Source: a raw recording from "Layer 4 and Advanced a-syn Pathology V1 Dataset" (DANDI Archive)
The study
Alpha-synuclein preformed fibrils, which seed Lewy-like aggregates, were injected into mouse primary visual cortex (V1), and neuronal calcium was imaged there in vivo months later, in layer 4 and at an advanced stage of pathology.

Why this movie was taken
It is one of many recordings made to follow V1 activity; nobody chose it for what it shows. Live Scnn1a-Cre:GCaMP8s mouse, 3 months after injection; the file does not say whether it got fibrils or was a control. Two-photon imaging of GCaMP8s, mainly in layer 4 excitatory neurons; it brightens when they fire and does not label aggregates. The run is labelled DG, read as drifting gratings; stimulus times are not stored. Left: fluorescence, fixed contrast. Right: same field, dF/F against each pixel's 30th percentile, black 0% to white +115%; fine speckle is noise, embossed edges are tissue motion. Raw rate 10 Hz, 4 frames averaged, so 0.4 s per frame; 150 frames, 0 to 59.6 s, excerpted from the run (raw frames 762-1361 of 1500). Frames were rigidly aligned and smoothed; brief events are blurred by averaging. Scale not recorded; the picture may be rotated or mirrored.

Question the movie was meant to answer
Which cells in this field change in calcium signal during the run, when, and do they change together or separately?

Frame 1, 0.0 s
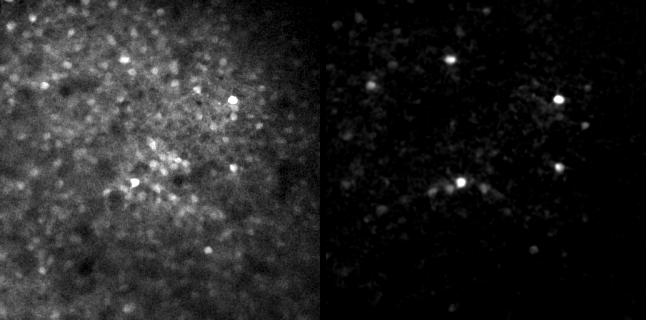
The field is a patch of mouse V1 in which layer 4 excitatory neurons carry GCaMP8s. These cells receive visual input from the thalamus and from one another, while local inhibition (largely unlabelled here) limits how many fire at once. Spikes open voltage-gated calcium channels, calcium binds the sensor, and the soma brightens quickly, then fades over a few hundred milliseconds or longer as calcium is cleared. In mouse V1 generally, neurons prefer different orientations but are intermingled, so a grating should recruit scattered cells rather than a solid patch. The run asks which cells are recruited, and whether together, in tissue that may or may not be seeded with alpha-synuclein fibrils.

At this moment activity is sparse. Four widely separated somata are far above their own baselines, a fifth is moderately raised, and a few are weakly raised, including neighbours flanking one strongly active cell; those could be co-active or partly share its neuropil signal. Most other somata are visible by resting fluorescence but near baseline, including much of the crowded central cluster, so their brightness probably reflects sensor level or resting calcium. The dark gaps are probably vessels. One frame cannot show whether the active cells started together or what drove them.

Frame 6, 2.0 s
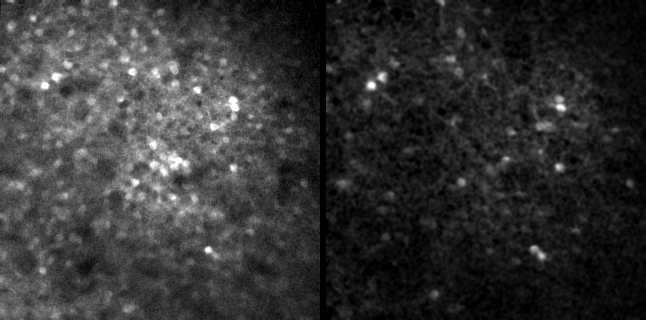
The active set is turning over: one scattered group of layer 4 cells quiets while another is recruited. Three of the four strongest somata fade progressively from the start, over a second or more. That is slow for GCaMP8s clearance after a single burst, so their firing probably tapers rather than stops at once. The fourth fades less, suggesting continued spiking.

The moderately active fifth cell strengthens by 0.8 s, and its immediate neighbour follows by 1.6 s. A pair far from them rises at 1.6-2.0 s, as does a soma touching one of the fading cells. Adjacent cells can therefore switch separately, so shared neuropil light cannot explain every neighbouring signal.

From 1.6 s the neuropil also rises across much of the field, around dark holes that stay low, and a few thin processes stand out. This probably reflects widespread synaptic and dendritic activity, perhaps a grating onset or an arousal change, although slight tissue movement could contribute.

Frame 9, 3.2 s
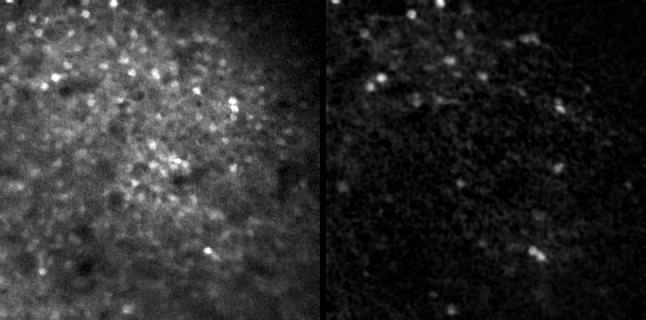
The brief field-wide rise ends while selected layer 4 cells keep firing or are newly recruited. The neuropil signal drops from 2.4 s and is low across the centre by 3.2 s, lingering mainly around the cells near the top border. Such a short rise fits a passing volley of synaptic and dendritic activity better than a sustained arousal change, though tissue movement is not excluded.

A soma cut by that border switches on strongly at 2.4 s and stays high, and others near it join by 3.2 s, so recruitment is staggered. An adjacent pair on the opposite flank from the tight two-cell group trades dominance: one fades while its neighbour stays high. In the tight group, one cell fades early and its partner only around 3.2 s. The pair far below stays elevated, implying repeated spiking.

These separate time courses suggest individual tuning or input, but without stimulus times that remains a guess.

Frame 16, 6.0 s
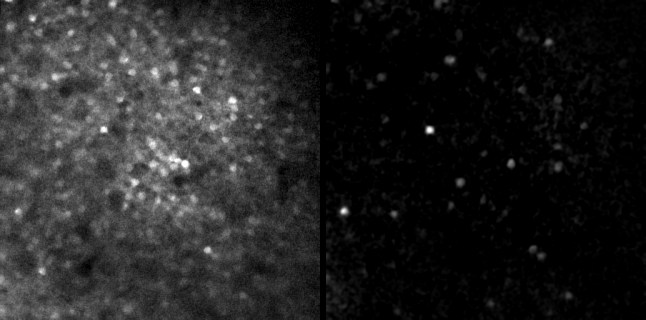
Layer 4 activity passes to a new scattered set of cells, with individual onsets rather than one joint switch. A neuron at the edge of the crowded central cluster brightens at 3.6 s and peaks at 4.0 s, lighting a thin process attached to its soma, probably a dendrite invaded by back-propagating spikes. The process is lost by 4.8 s while the soma fades more gradually, as expected if thin branches clear calcium faster.

A cell on the cluster's far side also peaks at 4.0 s, an isolated neuron switches on at 4.4 s and peaks at 4.8 s, and another near the border builds from 4.8 to 6.0 s. These last two stay high through 6.0 s, suggesting continued firing. A soma in the cluster dims, then recovers by 5.6 s, so cells can be re-recruited within seconds.

Meanwhile the flanking pair, the border cell and the lower pair decline. A second, weaker neuropil rise starts abruptly at 4.4 s, while the tissue is still sharp, and fades by 6.0 s. It is probably another volley of synaptic and dendritic activity, and the isolated neuron's onset coincides with it; only the softer image at 5.2 s points to defocus.

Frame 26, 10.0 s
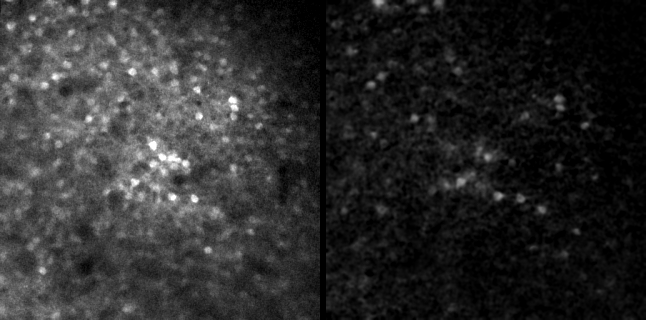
Activity now passes from isolated cells to the crowded central cluster, where neighbours become active nearly together. The isolated neuron and the left-border cell fade over 2-3 s, probably as spiking tapers, and the lower pair also declines. The upper-left pair that traded dominance at 3.2 s is re-recruited by 7.6-8.0 s, after which one cell stays raised and the other weakens.

Three somata along the cluster's lower edge follow: the two outer ones rise by 8.8 s, the middle one is clear by 9.2-9.6 s. Another cluster cell rises with them, while the edge neuron active since 3.6 s falls away. The cluster cell that was strong at 0.0 s and recovered at 5.6 s is recruited again by 9.2-10.0 s, whereas the far-side cell that peaked at 4.0 s stays silent. Haze between these cells suggests local dendritic and synaptic activity, perhaps with out-of-focus somata, unlike the earlier field-wide rise.

Shared thalamic input or recurrent excitation could explain this grouping. The right-flank pair and a top-border cell also rise by 9.2-10.0 s, so recruitment is not confined to the cluster. A brief crescent beside a dark gap at 7.2-8.4 s could be tissue motion.

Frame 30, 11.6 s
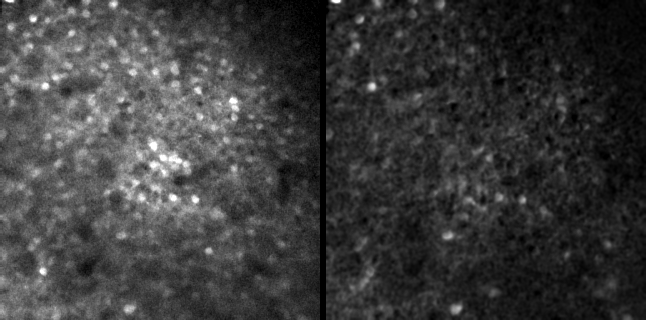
The clustered activity reaches its height and then breaks up cell by cell, while layer 4 cells outside it stay active or join in. In the lower-edge row, the outermost cell dims by 10.8 s, but the other two strengthen to 10.8-11.2 s and only one of them is clearly falling at 11.6 s. Two further cluster cells weaken gradually from about 10.8 s. Shared input may have helped start the group, but it did not hold its members to a common offset.

In the upper-left pair, one cell strengthens by 10.8 s and stays high as its neighbour remains at a modest, steady level, again showing separate control of adjacent neurons. Cells at the top corner and lower border are raised by 10.8 s and still active at 11.6 s, probably through repeated spiking.

Neuropil rises broadly in two steps, at 10.8 s and again at 11.6 s, when its texture turns coarse and embossed. The first step comes without visible displacement and probably reflects synaptic and dendritic activity; tissue movement probably contributes to the second. The right-flank pair's upper cell loses contrast and two somata appear at and below the cluster's lower edge in that frame, so these changes remain uncertain as firing.

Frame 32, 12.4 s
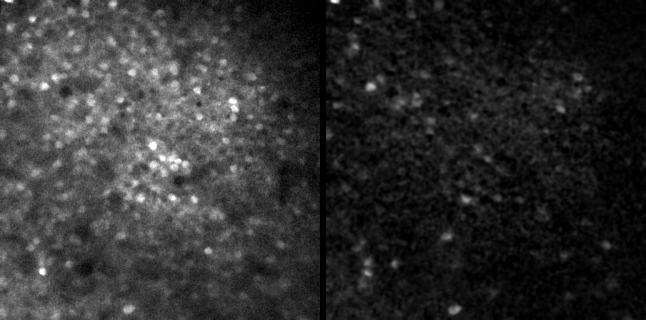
The broad fluorescence rise subsides, leaving a new sparse set of active layer 4 cells. The coarse neuropil texture weakens at 12.0 s and more by 12.4 s, as expected if brief tissue displacement contributed to it. The soma below the central cluster stays raised after the texture clears, so its signal probably did reflect firing, although it is now fading slightly.

Near the lower-left edge, two adjacent somata are distinct by 12.0 s. A separate neighbour is faint then and clearer at 12.4 s, so this local group joins in sequence, perhaps through shared input. Across the field, cells beside the persistently active upper-left neuron also rise, and a few on the right flank follow by 12.4 s.

The cluster's three-cell lower-edge row goes quiet by 12.0 s: two of its cells, still raised at 11.2 s, lose most of their signal within 0.4-0.8 s, close enough to suggest that their drive stopped together. A different cell at the cluster's lower edge, first visible at 11.6 s, strengthens by 12.0 s and stays raised, so new recruitment overlaps their offset. The lower-border soma remains active, probably through continued spiking.

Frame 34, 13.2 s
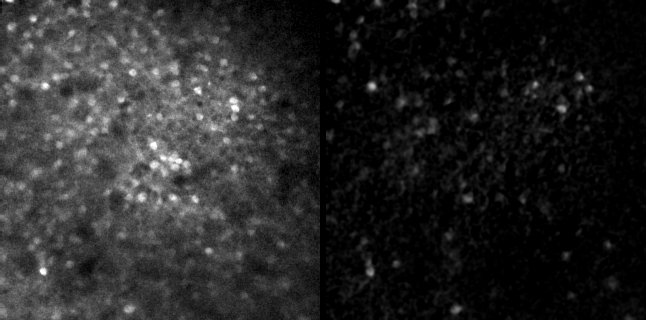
The residual neuropil signal clears while a small right-flank group of layer 4 cells strengthens, so activity contracts onto selected neurons. Background falls in steps through 12.8 and 13.2 s, consistent with declining synaptic and dendritic activity, though a slight tissue shift at 13.2 s could contribute. On the flank, three somata raised at 12.4 s persist and are clearer by 13.2 s, and another becomes distinct beside them. Because the first three stand out before the shift, firing is the likelier explanation for them; shared input is possible, but the fourth cell is less certain.

The upper-left neuron stays high throughout, probably through continued spiking, while its immediate neighbour fades. The soma below the central cluster falls to a weak signal and the newly recruited cell at the cluster's lower edge weakens, as expected if spiking tapers and calcium is cleared. In the lower-left group, one of the adjacent pair outlasts the other, so even cells recruited close together again decay separately.

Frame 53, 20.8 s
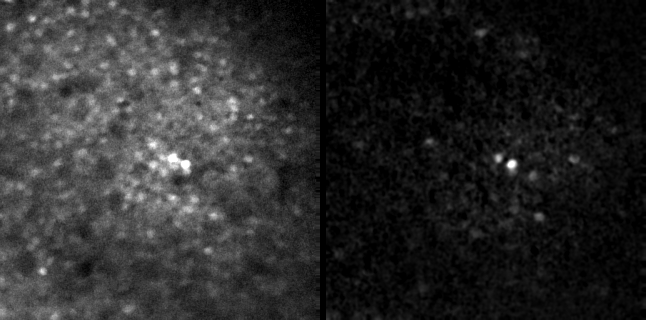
Layer 4 activity passes from the right flank, by way of a brief burst near the top border, back to the central cluster, where one neuron now dominates. The flank group peaks together at 14.4-15.2 s: two somata reach the display ceiling and their neighbours are weaker, while a separate upper-left corner group is also raised. The two strong cells stay high at 15.6 s, then decline over the next few seconds, probably as spiking tapers. This supports the earlier reading that the flank rise was firing. As they decline, a neuron near the upper-left border, one of those that joined at 3.2 s, bursts at 16.0-16.8 s and then fades.

At 16.8 s the cluster is quiet. By 18.4 s a neuron at its edge is intensely active and a thin process leads from its soma, probably a dendrite filled by back-propagating spikes. It lies at the same position as the cell that did this at 4.0 s, but now it stays high through 20.8 s, implying sustained firing. A weaker cell on one side is raised by 18.8 s and an adjacent soma on the other by 19.6 s, so neighbours mostly follow it; local excitation or overlapping tuning could explain this. Slight softening of the image at 17.2-17.6 s and 20.8 s makes the last flank decline and the final hazy rise less certain.

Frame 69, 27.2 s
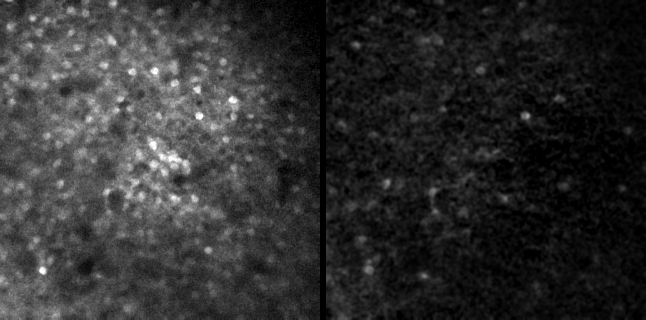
The long-firing cluster neuron winds down and the layer 4 network enters a quiet spell, then a different sparse set appears. That neuron stays intense through 22.0 s, then fades in steps to a trace by 26.0 s, as expected if its spiking tapers. Its adjacent partner loses more than half its signal already at 21.2 s and stays low, so the two are not locked together; tissue shifts in that frame, but the loss outlasts the shift. Other cells join as the neuron declines: two cluster neighbours and a lower-edge soma by 22.8 s, then separate upper-left cells and a lower-left pair by 24.0 s, when the partner is slightly clearer again.

At 25.2-26.0 s nearly all somata and neuropil are at or below baseline, with only faint residual cells. Somata remain sharp, so a shared lull in synaptic drive is more likely than defocus, though a change in light could contribute. It need not be a gap between gratings, because lulls of similar depth occur in a spontaneous-activity run of the same mouse.

By 26.8 s neuropil recovers, and at 27.2 s one upper-right soma stands out, with weaker scattered cells. A crescent beside a dark gap suggests tissue movement, so renewed firing is only probable.

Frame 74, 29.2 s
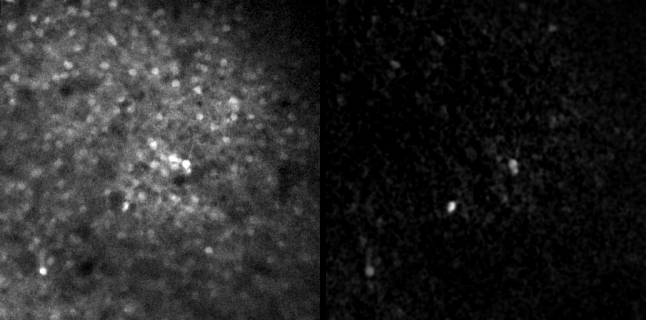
The weak, scattered activity gives way to strong firing in a few layer 4 cells as the neuropil falls silent around them. The upper-right soma fades by 28.0 s, before somata smear at 28.4 s, so its rise was probably a short burst that ended. The smear fits brief tissue movement and makes that moment's diffuse signal unreliable.

A neuron beside the dark gap at the central cluster's lower-left edge is barely raised at 28.4 s but intense by 28.8 s and still high at 29.2 s. Such a steep onset in a compact soma, with its neighbours flat, fits a spike burst. On the cluster's opposite edge, two touching somata emerge from haze at 28.8 s and strengthen by 29.2 s, so the two sites rise in sequence. A lower-left soma stays moderately raised, with a faint streak that may be a dendrite.

By 29.2 s most other cells and neuropil are near baseline, so the firing cells probably receive selective drive rather than a field-wide volley.

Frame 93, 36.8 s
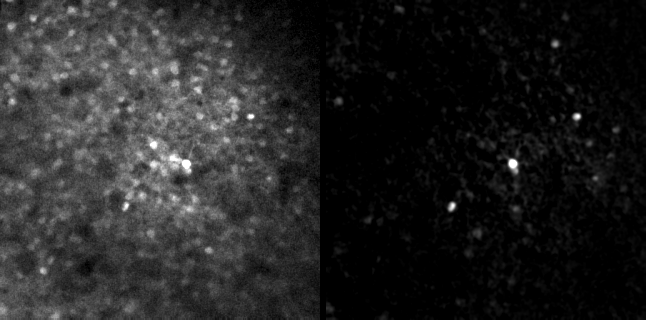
Two sites in the central cluster now fire repeatedly while other layer 4 neurons join one after another. The lower-left-edge neuron and the touching pair both strengthen by 30.4 s, fall to moderate or low levels through 31.6-35.6 s, and are strong again by 36.0-36.8 s. The edge neuron never returns to baseline for about 8 s, far longer than GCaMP8s needs to clear one burst, so it probably keeps spiking. The parallel rises suggest some shared drive: both sites also peaked at 4.0 s. They are not locked, since the edge neuron was silent during the pair's long bout from 18.4 s.

Between those peaks, a cluster neighbour is raised at 31.6-32.8 s, and a right-flank neuron switches on by 32.4 s. From 33.2 to 34.0 s neuropil sinks to its lowest level so far and then rebounds abruptly at 34.4 s, yet the edge and flank neurons stay raised. Selective firing thus outlasts a lull in the surrounding synaptic activity, and because these cells hold steady, dimmer illumination would not explain it. Another cluster cell appears with the rebound, and the flank neuron peaks at 34.8-35.6 s.

At 36.8 s one soma of the pair dominates and a thin process extends from it, probably a dendrite. It is the neuron active at 4.0 and 18.4 s, judged by position, perhaps re-recruited by similar input. Such persistence alone does not indicate synuclein pathology.

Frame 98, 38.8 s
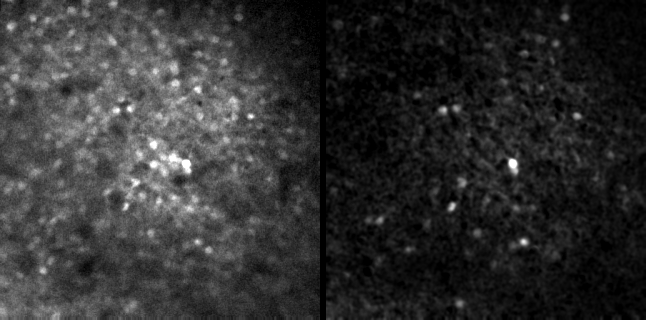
One layer 4 neuron in the central cluster keeps firing at full strength while the other established cells weaken or hold and a new scattered set joins. Its soma stays near or above the display ceiling through 38.8 s, so changes in its rate could be hidden, but calcium this persistently high implies continued spiking. The thin process stays traceable to 38.4 s, supporting a dendrite filled by back-propagating spikes. The lower-left-edge neuron dips at 37.2 s but then holds at a strong level through 38.8 s, so both cluster sites are still active. The right-flank neuron declines.

Neuropil is low at 37.2 s, then climbs in steps across the field to 38.8 s, probably as synaptic and dendritic activity returns. Recruitment is staggered alongside it: a top-border cell appears at 37.6 s, and a soma below the cluster builds from 37.6 to 38.4 s. Two somata flanking a small dark gap above the cluster then rise within one frame of each other, the left one first and more strongly at 38.4 s, and stay raised, perhaps through common input. Rising network drive could be bringing them to threshold at different times.

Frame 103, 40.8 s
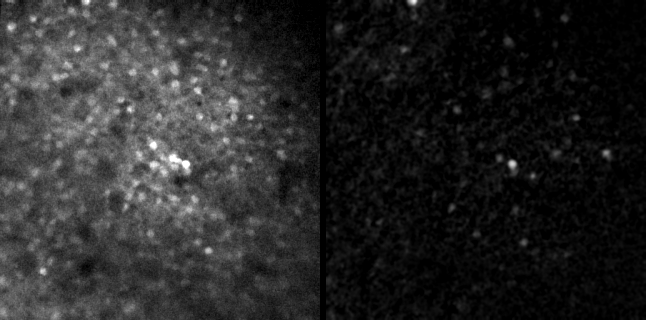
The neuropil rise peaks and then collapses, leaving a few layer 4 cells active. At 39.2 s it is strongest between the central cluster and the right flank, while much of the left side is already low, so this volley of probable synaptic and dendritic activity is regional. A bent, thin process lights up above the cluster and is mostly lost by 40.0 s, probably a dendrite, though slight tissue movement could contribute.

With the volley, a far-right neuron switches on abruptly, and two flank somata and a cluster neighbour rise more weakly, as expected if shared drive recruits them. The far-right cell stays high to 40.4 s, outlasting the neuropil, so it probably keeps firing. A top-border cell starts to rise only at 39.6 s and is strong by 40.4-40.8 s, when the neuropil is low, implying separate drive.

The lower-left-edge neuron now ends its bout of about 11 s, losing half its signal between 39.2 and 40.0 s, while the dominant cluster neuron only begins to dim at 40.4 s; the soma below the cluster also fades. Of the two cells flanking the dark gap, the left one is already fading at 39.2 s as the right one peaks, and both are weak by 40.0 s, so their near-joint onset did not give matched peaks.

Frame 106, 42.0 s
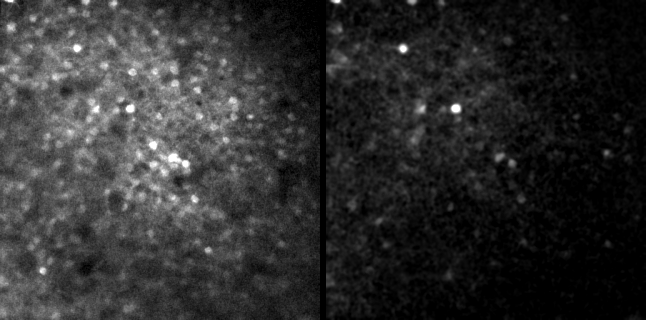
Two well-separated layer 4 neurons fire strongly together as a new regional rise in drive reaches their side of the field. One is the upper-left neuron and the other is probably the cell beside the small dark gap that outlasted its partner. Both are weakly raised at 40.8 s, slightly stronger by 41.2 s, then jump to intense at 41.6 s and hold through 42.0 s, suggesting a few spikes followed by a burst. Their matched onset at a distance fits common input, though it could be coincidence.

Neuropil rises with them across the upper-left half while the far right and lower right stay low, the reverse of the 39.2 s pattern. Regional synaptic and dendritic activity is the likely source. Two elongated hazy patches left of the gap cell grow over the same frames, perhaps dendrites or slightly out-of-focus somata, and a corner cell joins at 42.0 s.

In the central cluster, the long-dominant neuron keeps dimming as its neighbour strengthens to match it, so the two remain independently driven.

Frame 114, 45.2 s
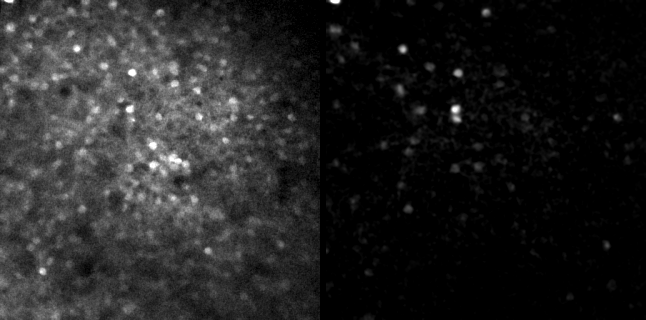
A third layer 4 neuron joins the two already firing on this side of the field, while the regional drive ebbs, briefly returns and ebbs again. Lying above the gap cell, it is a ring at 42.4 s, as expected for a sensor largely excluded from the nucleus, and is intense by 43.2 s. A thin process, probably its dendrite, is already faintly visible at 42.4 s, clearest at 43.2 s and nearly lost by 44.0 s, while the soma fades only from about 44.8 s. Back-propagating spikes with faster clearance in the thin branch fit this, though early synaptic calcium could contribute.

The upper-left neuron dims gradually, whereas the gap cell stays high and a corner neuron, cut by the border, sits at the display ceiling from 42.4 s, probably by continued spiking. A small soma or process touching the gap cell's lower side strengthens through 44.8 s.

The central cluster's pair falls to near baseline by 43.2 s, ending the dominant neuron's long bout. Neuropil on this side picks up again at 43.2-44.0 s, as the third neuron peaks, and is low by 45.2 s. Several weak somata then stand out against the quiet background without any visible displacement, so weak firing is plausible.

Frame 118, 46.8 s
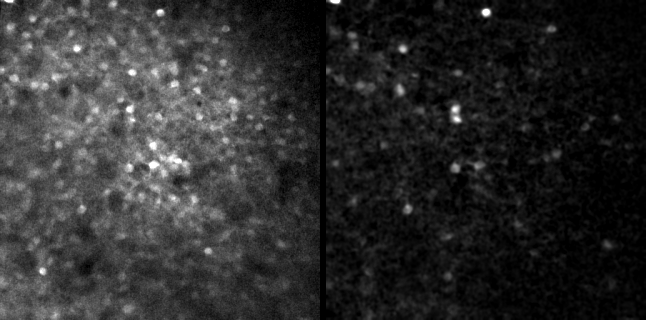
Layer 4 passes through a brief lull and then a new volley, during which some already active cells strengthen and others fade. Neuropil falls almost to baseline by 46.0 s, and the weak somata seen at 45.2 s dim with it, suggesting a shared drop in drive. At 46.4 s it rises over much of the field, probably from returning synaptic and dendritic activity, although a small focus or light change could contribute.

A top-border neuron, only weakly raised until 46.0 s, strengthens with that rise and is intense by 46.8 s, as expected for a spike burst. Two somata at the central cluster's left edge recover more modestly, one slightly before the other.

The cell above the gap cell keeps fading through the volley, so renewed drive is selective. The gap cell dims slightly while the small body touching it brightens to match it. These opposite trends favour a separate neuron, though a dendrite with its own calcium signal remains possible.

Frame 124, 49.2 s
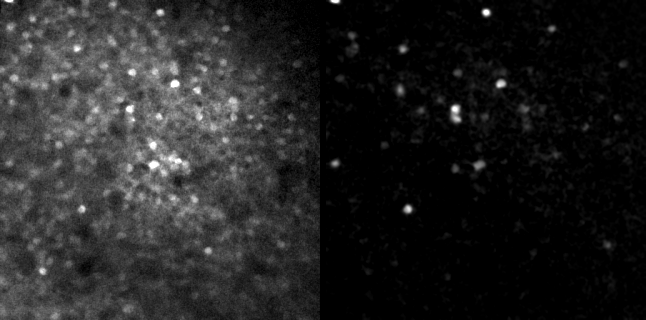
The widespread volley ebbs while selected layer 4 neurons burst at different moments. Two separated somata, one below and left of the central cluster and one near the left border, jump at 47.2 s and peak around 47.6 s. Both remain raised at 49.2 s, which suggests bursts followed by tapering spiking. A weaker cell between them also peaks at 47.2 s but fades sooner, so shared input may have started all three without fixing their durations.

A neuron above and right of the gap cell is faint at 48.0 s and intense by 48.8 s. It rises as neuropil activity contracts toward its region, probably driven by that local input. Elsewhere neuropil falls, and by 49.2 s most of it is near baseline, though a small focus or light change may add to the last step.

The top-border neuron and the gap cell stay high throughout, implying continued firing. At the cluster's left edge, one soma fades while its neighbour strengthens to 48.8 s, so their recovery in the volley was only briefly shared.

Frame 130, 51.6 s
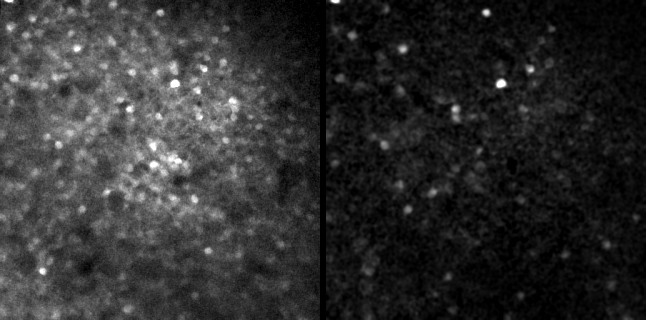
The earlier bursts run down while neuropil activity gradually returns and layer 4 recruits new cells. The soma below and left of the central cluster falls to about half its peak signal by 50.8 s, and the cluster's left-edge cell also fades, as expected when spiking tapers. The gap cell and the body touching it now decline roughly in parallel, so this interval does not settle whether they are separate neurons. The corner neuron stays near the display ceiling throughout, probably still spiking.

Above and right of the gap cell, a short row of somata becomes distinct at 50.0 s, perhaps through common input, but only the lowest is strong by 51.6 s. The neuron beside the gap cell's region that burst at 48.8 s holds to 50.0 s, dims by 50.8 s, then is intense again by 51.2-51.6 s, probably a second burst.

Neuropil rises slowly across most of the field from 50.0 s. This fits recovering synaptic drive, though such an even rise could partly be focus or light. A left-side soma strengthens steadily from 50.8 s, and a cell left of the cluster's lower edge, briefly raised at 50.0 s, returns at 51.6 s; it is not the lower-left-edge neuron of the 28.8-40 s bout, which stays silent.

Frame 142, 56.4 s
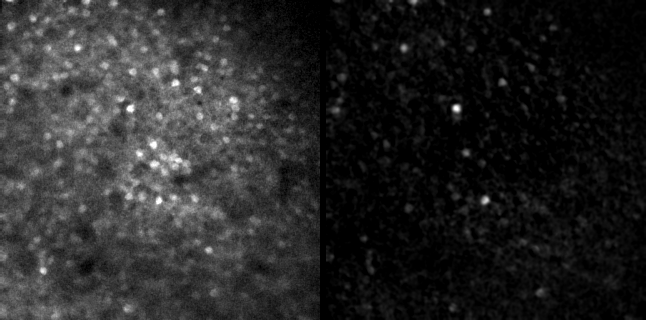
The gap cell fires in a renewed, sustained bout while the other strong neurons wind down, and activity then returns to the central cluster. Its soma, raised but below its earlier level through 52.8 s, is intense by 53.2 s and still high at 56.4 s, so it probably keeps spiking. The small body touching it fades steadily from 53.2 s to a trace, opposite to the gap cell, which again favours a separate neuron, or at least a compartment with its own calcium.

The neuron above and right of them stays intense to 54.0 s, then drops by 54.8 s and fades on, as expected once a burst ends. The corner neuron leaves the display ceiling at 53.6 s, flares once more at 54.4 s and is weak by 55.6 s, ending a bout of about 12 s. A left-side soma peaks at 53.6 s and declines; the short row and the cell left of the cluster's lower edge also quiet.

Neuropil rises across nearly all of the field to a peak at 53.6 s, least in the upper right, and collapses by 54.8 s; small displacements from 53.6 s and at 56.4 s show that tissue movement contributes to its texture. Two cluster cells, one on its lower edge, are weak at 55.6 s, and the lower-edge one is strong by 56.0 s. Because both appear before the later movement, recruitment is likely.

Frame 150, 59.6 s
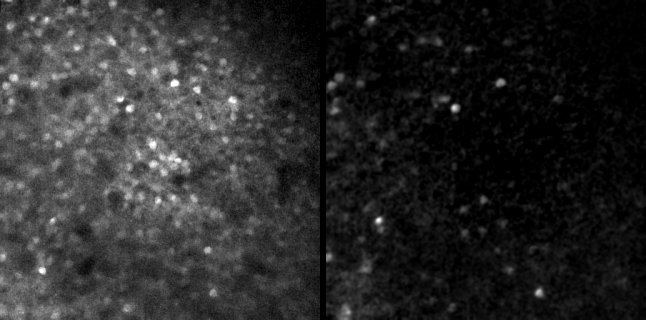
Layer 4 activity ends the excerpt by shifting from the central cluster toward the left side of the field. The cluster's lower-edge neuron drops by about half from 56.8 to 57.6 s and lingers weakly, suggesting that its burst ended. From then, neuropil is lowest in the upper right while the left and lower left build, probably through regional synaptic and dendritic drive, though a slight tilt or focus change could produce a similar gradient. Brief field-wide dips interrupt this at 57.2 and 58.8 s.

Recruitment there is staggered: upper-left cells appear by 57.6 s and then weaken, left-border cells follow by 58.4 s, and a neuron only weakly raised at 58.8 s is intense by 59.2 s with a faint extension below it, perhaps a dendrite. The lower-border soma strengthens gradually on its own. The gap cell dims until 58.8 s and then brightens again by 59.6 s, as does the neuron above and right of it, while a hazy body on its upper-left side is weakly raised; the partner across the gap stays silent.

Over the minute, neighbours sometimes started together during shared drive, but most cells kept separate onsets and durations. Without stimulus times or treatment identity, neither tuning nor a synuclein effect can be inferred.

